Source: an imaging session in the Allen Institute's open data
# Fast motion quiets most inhibitory neurons in a patch of mouse visual cortex

A stronger stimulus might be expected to recruit more inhibition. In this patch of primary visual cortex, most inhibitory neurons did the opposite. They were busiest when the screen was blank or nearly so, they grew quieter as contrast rose, and fast-moving stripes pushed three quarters of them below their blank-screen level. Only about one cell in seven grew steadily more active with contrast, and just 17 of 586 responded strongly to the fastest motion.

These differences did not need a stimulus to reveal them. The cells that strong patterns suppressed were the ones that running excited, and a cell's visual response could be predicted from which other cells it fluctuated with in front of an empty screen.

## The circuit and the experiment

Cortical inhibitory neurons fall into a few families. Parvalbumin (PV) cells mainly inhibit the cell bodies of excitatory neurons, and somatostatin (SST) cells their dendrites. VIP cells mainly inhibit SST cells, which inhibit them in return. Further families, called Lamp5 and Sncg, are concentrated near the surface. In this mouse the calcium indicator jGCaMP8s was targeted to all inhibitory neurons. The families could therefore be watched together but not told apart, and every family name attached to a cell below is a guess.

The animal, a five-month-old male from an Allen Institute study of learning, had no task that day. It watched a screen for an hour, head-fixed on a disc, and ran on 30% of trials. Eight planes, each 400 µm across and 40 to 305 µm deep, were imaged about 9.5 times a second. They span roughly layers 1 to 3 and yielded 586 cell bodies, not counting likely duplicates and unreliable signals.

The mouse saw 1,092 drifting gratings in eight directions, each lasting two seconds and followed by one second of grey. Some blocks varied contrast from 5% to 80% at a drift rate of one cycle per second (1 Hz). Others held contrast at 80% and varied speed from 1 to 15 Hz. Stripe width never changed, so faster motion also meant faster flicker. Twenty-eight blank trials provide the reference. Six minutes of grey screen separated the two halves of the session. The logged stimulus times were 20 seconds early and were realigned. Which trial showed which grating was inferred from the numbering of the conditions and checked against the responses.

Activity is given as ΔF/F, the percentage by which a cell's fluorescence exceeds its slow baseline, and differences are given in percentage points. Responses cover the last 1.5 seconds of a grating and allow for the cell's level just beforehand.

## Fast gratings suppress three cells in four

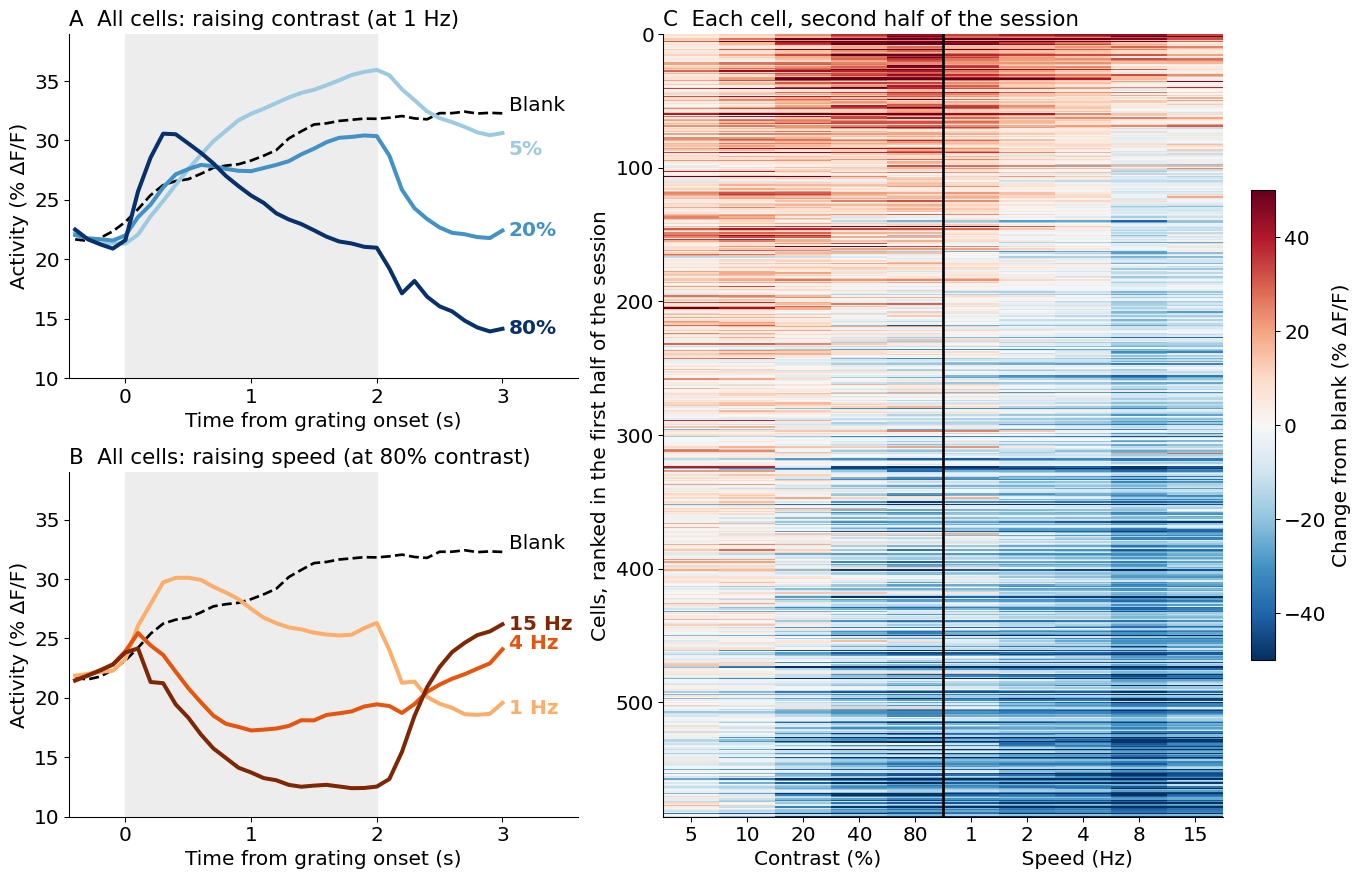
The population averaged 30% ΔF/F on blank trials. It fell to 27% with a 1 Hz grating, 18% at 4 Hz, and 13–14% at 8 and 15 Hz. The two fastest speeds significantly suppressed 438 cells (75%) and excited 60 (10%), whereas shuffled trials typically yielded none. Cells kept their ranking from one half of the session to the other (correlation 0.90; panel C).

Slow and fast gratings acted with different time courses (panel B). A slow grating first lifted the population for about half a second, then let it sag, and activity dropped a further 7 points once the grating vanished. A 15 Hz grating pulled activity below the blank level within about 0.2 seconds. When it vanished, the cells recovered 13 points in under a second. On blank trials activity kept climbing for about 1.5 seconds, so the usual one-second pause was too short for the circuit to recover.

Running does not explain the suppression, though eye movements could not be checked. Running speed did not differ between grating speeds, and fast gratings gave less activity than slow ones in 90% of cells when the mouse was still and 88% when it ran. Stray light from the surrounding mesh of axons and dendrites, the neuropil, does not explain it either. The neuropil dimmed by 8%, but 374 cells remained suppressed even with all of its signal subtracted. The prompt onset and recovery also argue against shadows from dilating blood vessels.

A likely mechanism is a loss of excitation. Other work shows that mouse cortex behaves as a tightly coupled network in which inhibition stabilises strong recurrent excitation (Sanzeni and colleagues, eLife, 2020). In such networks excitatory and inhibitory cells can fall together. Fast gratings may drive the upper layers poorly while still engaging some source of suppression. Excitatory cells were not recorded, so this remains a hypothesis.

## Contrast hands activity from one set of cells to another

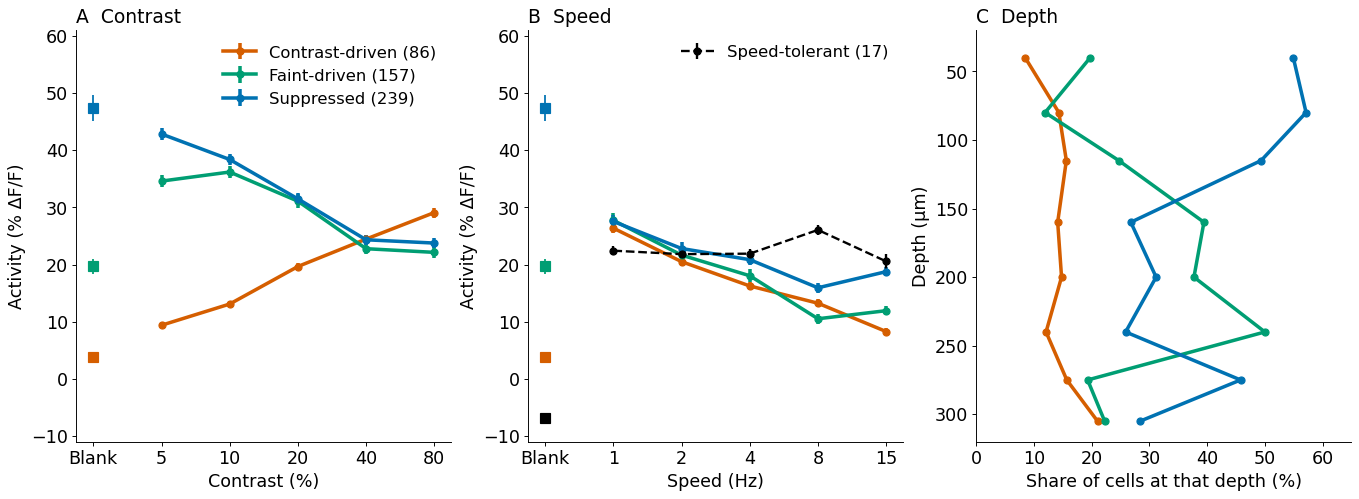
Strong gratings (40–80% contrast) gave less activity than faint ones (5–10%) in 70% of cells, and more in only 16%. Three patterns covered most of the population (panel A).

Suppressed cells, 239 in number (41%), were most active with nothing on the screen. They fell from 47% ΔF/F on blanks to 24% at high contrast, and had already lost 9 points at 10% contrast.

Faint-driven cells, 157 in number (27%), rose from 20% on blanks to 35% for the faintest grating. They built up slowly, taking 0.7 seconds to reach half their peak. An 80% grating gave them only a brief rise, which peaked at 0.4 seconds and had gone by the end of the stimulus.

Contrast-driven cells, 86 in number (15%), sat near baseline on blanks and climbed with each doubling of contrast to 29%. At full contrast they reached half their peak in 0.2 seconds. The suppressed cells took 0.8 seconds to complete half their fall, although the slow decay of calcium exaggerates that lag.

The remaining 104 cells fitted none of these patterns, and the groups are cuts through a continuum. Cells sorted in the first half of the session nevertheless kept their profiles in the second, except that faint-driven cells then retained about half their response at high contrast.

The mixture changed with depth (panel C). Suppressed cells made up 54% of the population at 40–115 µm and 28% at 160–240 µm, but rebounded to 46% in the plane at 275 µm. Faint-driven cells peaked in the middle band at 42%, twice their share above or below. Contrast-driven cells were a minority everywhere.

Earlier work found that SST cells respond at high contrast and VIP cells at low contrast, with strong gratings suppressing VIP cells (Millman and colleagues, eLife, 2020). Another study found Sncg cells suppressed by gratings, but every other family mostly excited (Bugeon and colleagues, Nature, 2022). One reading is that the contrast-driven cells include SST cells, which inhibit a mixture of VIP, Sncg and perhaps Lamp5 cells.

The faint-driven cells partly fit the VIP description. They preferred low contrast, and nearly half shared one oblique preferred direction. But published VIP responses were largely confined to roughly front-to-back motion, whereas this group rose for all eight directions, by 6 to 24 points. It may mix VIP cells with PV cells that follow the local excitatory population.

## Seventeen cells keep responding at every speed

If contrast-driven cells caused all the suppression, they should work hardest when it is deepest. They did not. Their response shrank from 23 points above blank at 1 Hz to under 5 points at 15 Hz, while the suppression of other cells deepened (panel B above). Nor did the contrast-driven and suppressed groups oppose each other on repeats of the same grating. They tended to rise and fall together (correlation 0.53), although stray light may contribute, since the figure fell to about 0.1 with all neuropil signal subtracted.

A small set was largely exempt from the loss of drive. Seventeen cells, 16 of them contrast-driven, responded strongly to fast gratings and stayed about 30 points above blank at every speed. All lay at 160 µm or deeper, with none among the 232 shallower cells. Cells picked out in the first half of the session showed the same flat profile in the second. Subtracting the dimming neuropil may flatter that profile. With it left in, their response halved between 1 and 15 Hz, but 15 of the 17 still brightened significantly for fast gratings.

These few cells could supply some of the inhibition that persists at high speed, perhaps as a subtype of SST cell. The evidence stops short of showing it. Their trial-to-trial relation to the suppressed cells was weak, and its sign depended on the neuropil subtraction. Inhibitory cells below the imaged depth, or reduced input from the thalamus, are equally plausible sources.

## Running excites the cells that gratings suppress

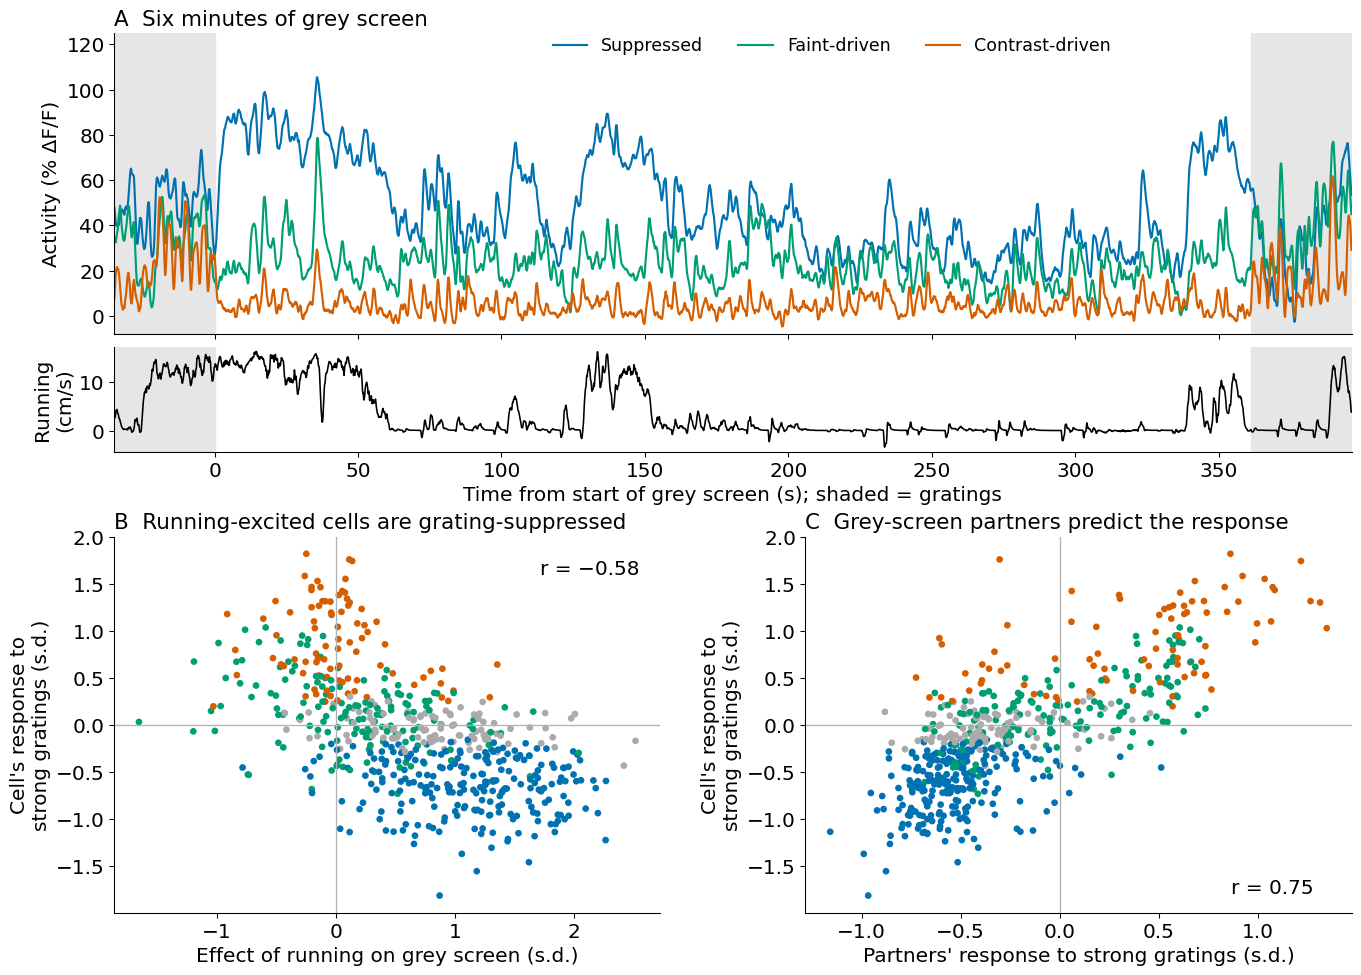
When the gratings stopped, the suppressed cells surged and the contrast-driven cells fell quiet, although the mouse ran steadily through the change (panel A). For the next six minutes, which held four running bouts, the suppressed cells tracked locomotion. They averaged 32% ΔF/F at rest and 74% during running, and 97% of them increased. Faint-driven cells gained only about 5 points, and contrast-driven cells almost nothing.

Across all cells, the more running excited a cell on the grey screen, the more strong gratings suppressed it (correlation −0.58; panel B, with ungrouped cells in grey). The relation held, at −0.45, when visual responses came only from trials without running.

Contrast-driven cells did respond to running once they had something to see. With strong gratings they averaged 22% in the still mouse and 34% in the running mouse, and a boost appeared in all four stimulus blocks. The suppressed cells were also more active on those running trials, so running did not simply tip a seesaw between the groups.

This is only a partial match to SST cells. In other work they largely ignored running in darkness, but gained from it on a grey screen much as they did with gratings (Pakan and colleagues, eLife, 2016). The contrast-driven cells needed a pattern, so they may not be typical SST cells. One possibility is that arousal signals such as acetylcholine excite the suppressed cells directly, while contrast-driven cells inherit the effect of running through visually driven excitation. No pupil measurement was available to separate arousal from movement.

## Spontaneous partners share visual responses

On the grey screen, one common fluctuation accounted for 33% of the variance in the cells' activity, or 19% when running was left out. Cells took part unequally. Two suppressed cells in different planes had an average correlation of 0.43 (0.24 without running), and two faint-driven cells 0.20. The nearly silent contrast-driven cells were only weakly tied to one another, at 0.10, or to suppressed cells, at 0.05.

These partnerships carried detailed information. A cell's response to strong gratings correlated at 0.75 with the average response of its ten closest grey-screen partners in other planes (panel C). Shuffling cells within planes rarely gave more than 0.12. The figure was 0.72 without the running periods and 0.76 with the neuropil fully subtracted.

Position mattered far less. A cell's ten nearest physical neighbours predicted its response at only 0.10. Pairs less than 50 µm apart across the cortex were barely more correlated than pairs over 300 µm apart (0.24 against 0.20).

Cells that fluctuate together are thus interleaved across the whole imaged patch, though they need not be connected. Inhibitory cells of the same molecular type are known to fluctuate together (Bugeon and colleagues, 2022). Shared inputs and receptors within a type probably set both a cell's spontaneous partners and its response to vision.

## One cell in six has four preferred directions

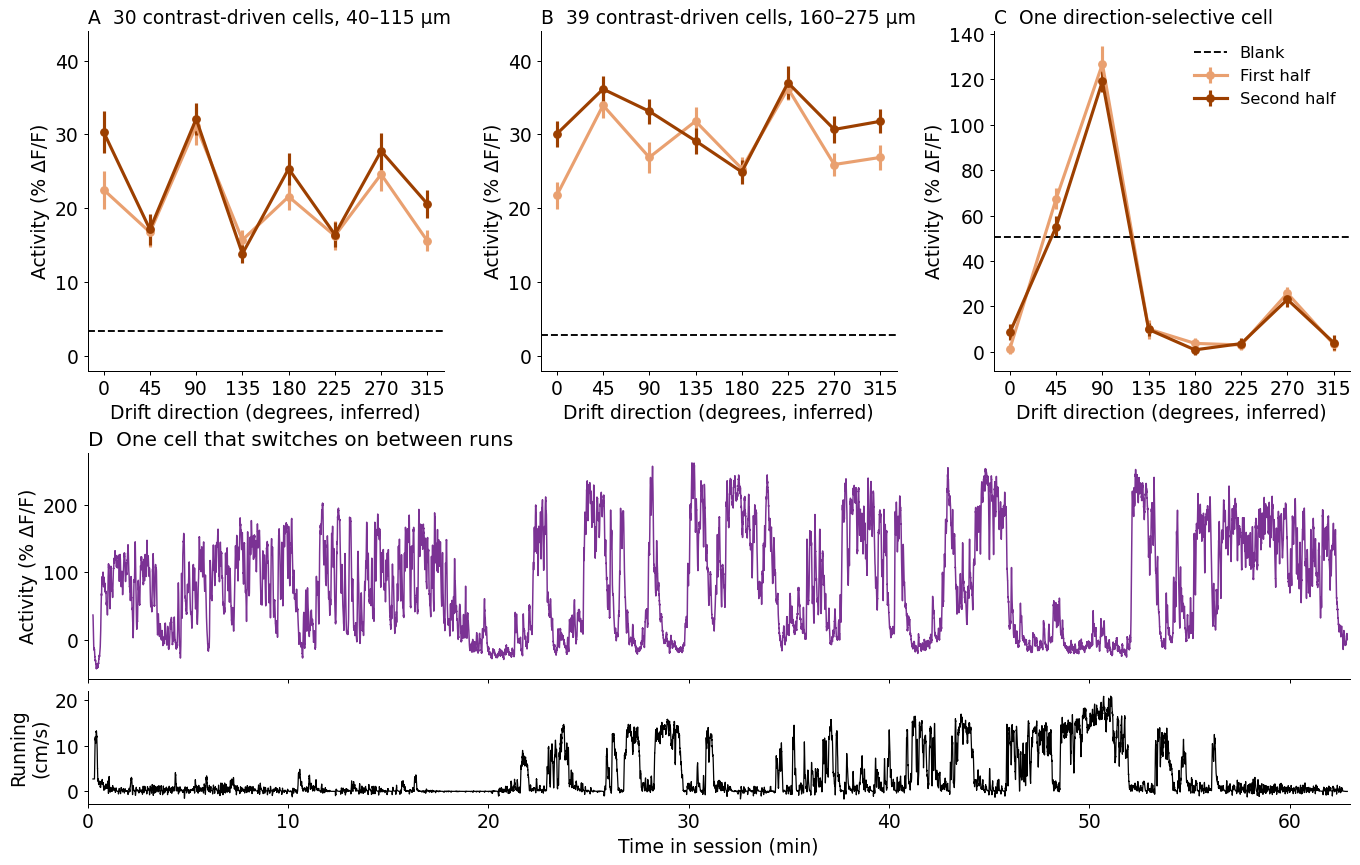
Direction was a minor influence on the typical cell, explaining 5% of its response variance against 21% for contrast and speed. Together, though, the cells identified which of eight directions had been shown on 91% of held-out trials. They still managed 76% at 15 Hz, when most were suppressed.

An ordinary orientation-tuned neuron has two peaks, for opposite directions, and that shape made up the largest share of repeatable direction tuning, 46%. Unexpectedly, a pattern alternating between cardinal (horizontal or vertical) and diagonal directions made up another 37%. In 94 cells, each of the four cardinal directions beat all four diagonals, a count reached by fewer than one shuffle in a hundred. About 70 had this shape with the neuropil fully subtracted. Counting two-peaked cells as well, 305 significantly favoured cardinals and 91 favoured diagonals, and the preferences repeated across the two halves of the session (correlation 0.89).

Among contrast-driven cells the preference changed with depth. At 40–115 µm, 25 of 30 favoured cardinals, and the group had four clear peaks (panel A). At 160–275 µm, 23 of 39 favoured diagonals and only eight favoured cardinals (panel B). These deeper cells were not a mirror image of the shallow ones. Most of the 23 preferred the same diagonal axis, and in only two did every diagonal beat every cardinal. The deepest plane leaned cardinal again. Individual preferences were similar in the still and running mouse, but the average cardinal bias was significant only during running.

An inhibitory cell that pools many excitatory neighbours would inherit any surplus of vertical and horizontal preferences among them. There is also a duller possibility. The bias changed across the imaged field (correlation about 0.3 with position), so it may depend on how the gratings met the screen's edges at this part of the visual map. The four peaks are secure, but calling them cardinal relies on the inferred direction labels.

## Dense activity, and a few exceptions

These neurons were far from sparse, although wholly silent ones may have gone undetected. The median cell spent 36% of the session clearly above its own floor, and about 38% of cells were elevated at a typical moment. Large calcium transients came about six times a minute, rose about 65 points and lasted 1.4 seconds at half height. They probably reflect swells in ongoing firing rather than single spikes. Such sustained activity is what gives a stimulus room to signal by suppression. Only 15 cells had traces dominated by occasional large bursts. Seven lay in the shallowest plane, where they made up 10% of cells, against under 2% elsewhere.

Two cells, both 275 µm deep, stood apart. One was sharply direction-selective (panel C). From 51% ΔF/F on blanks, strong slow gratings raised it to 123% for one direction and lowered it to 10% or less for five others. Direction explained 64% of its response variance. It may receive narrowly tuned excitation on top of the general suppression.

The other behaved like a slow switch (panel D). It held plateaus near 150% ΔF/F for up to four minutes, and was on for 65% of resting time but only 9% of running time. It typically came on 5 to 15 seconds after a run ended. That delay argues against a movement artefact, as does its surrounding neuropil, which changed by less than 1%. A second cell, about 350 µm away in another plane, followed a similar course (correlation 0.60).

A rare class of long-range inhibitory neurons, the Sst-Chodl cells, is active during low arousal and mostly silent during high arousal (Ratliff and colleagues, Nature, 2026). The switching cell could be one. Against that guess, it also fell silent during a long motionless stretch around minute 20. It may instead mark an intermediate state, awake but not running.

## What this session adds

All of this comes from one site in one mouse, and calcium at the cell body does not measure the inhibition a cell delivers. A few strongly driven cells could outweigh many quieted ones. What the session does show is that contrast, speed and running each change which inhibitory cells are active. A blank screen and a running mouse favour a large group that is commonest near the surface. Faint patterns add cells at middle depths, and strong slow patterns shift activity to a minority. Fast patterns leave only a handful of deeper cells strongly driven.

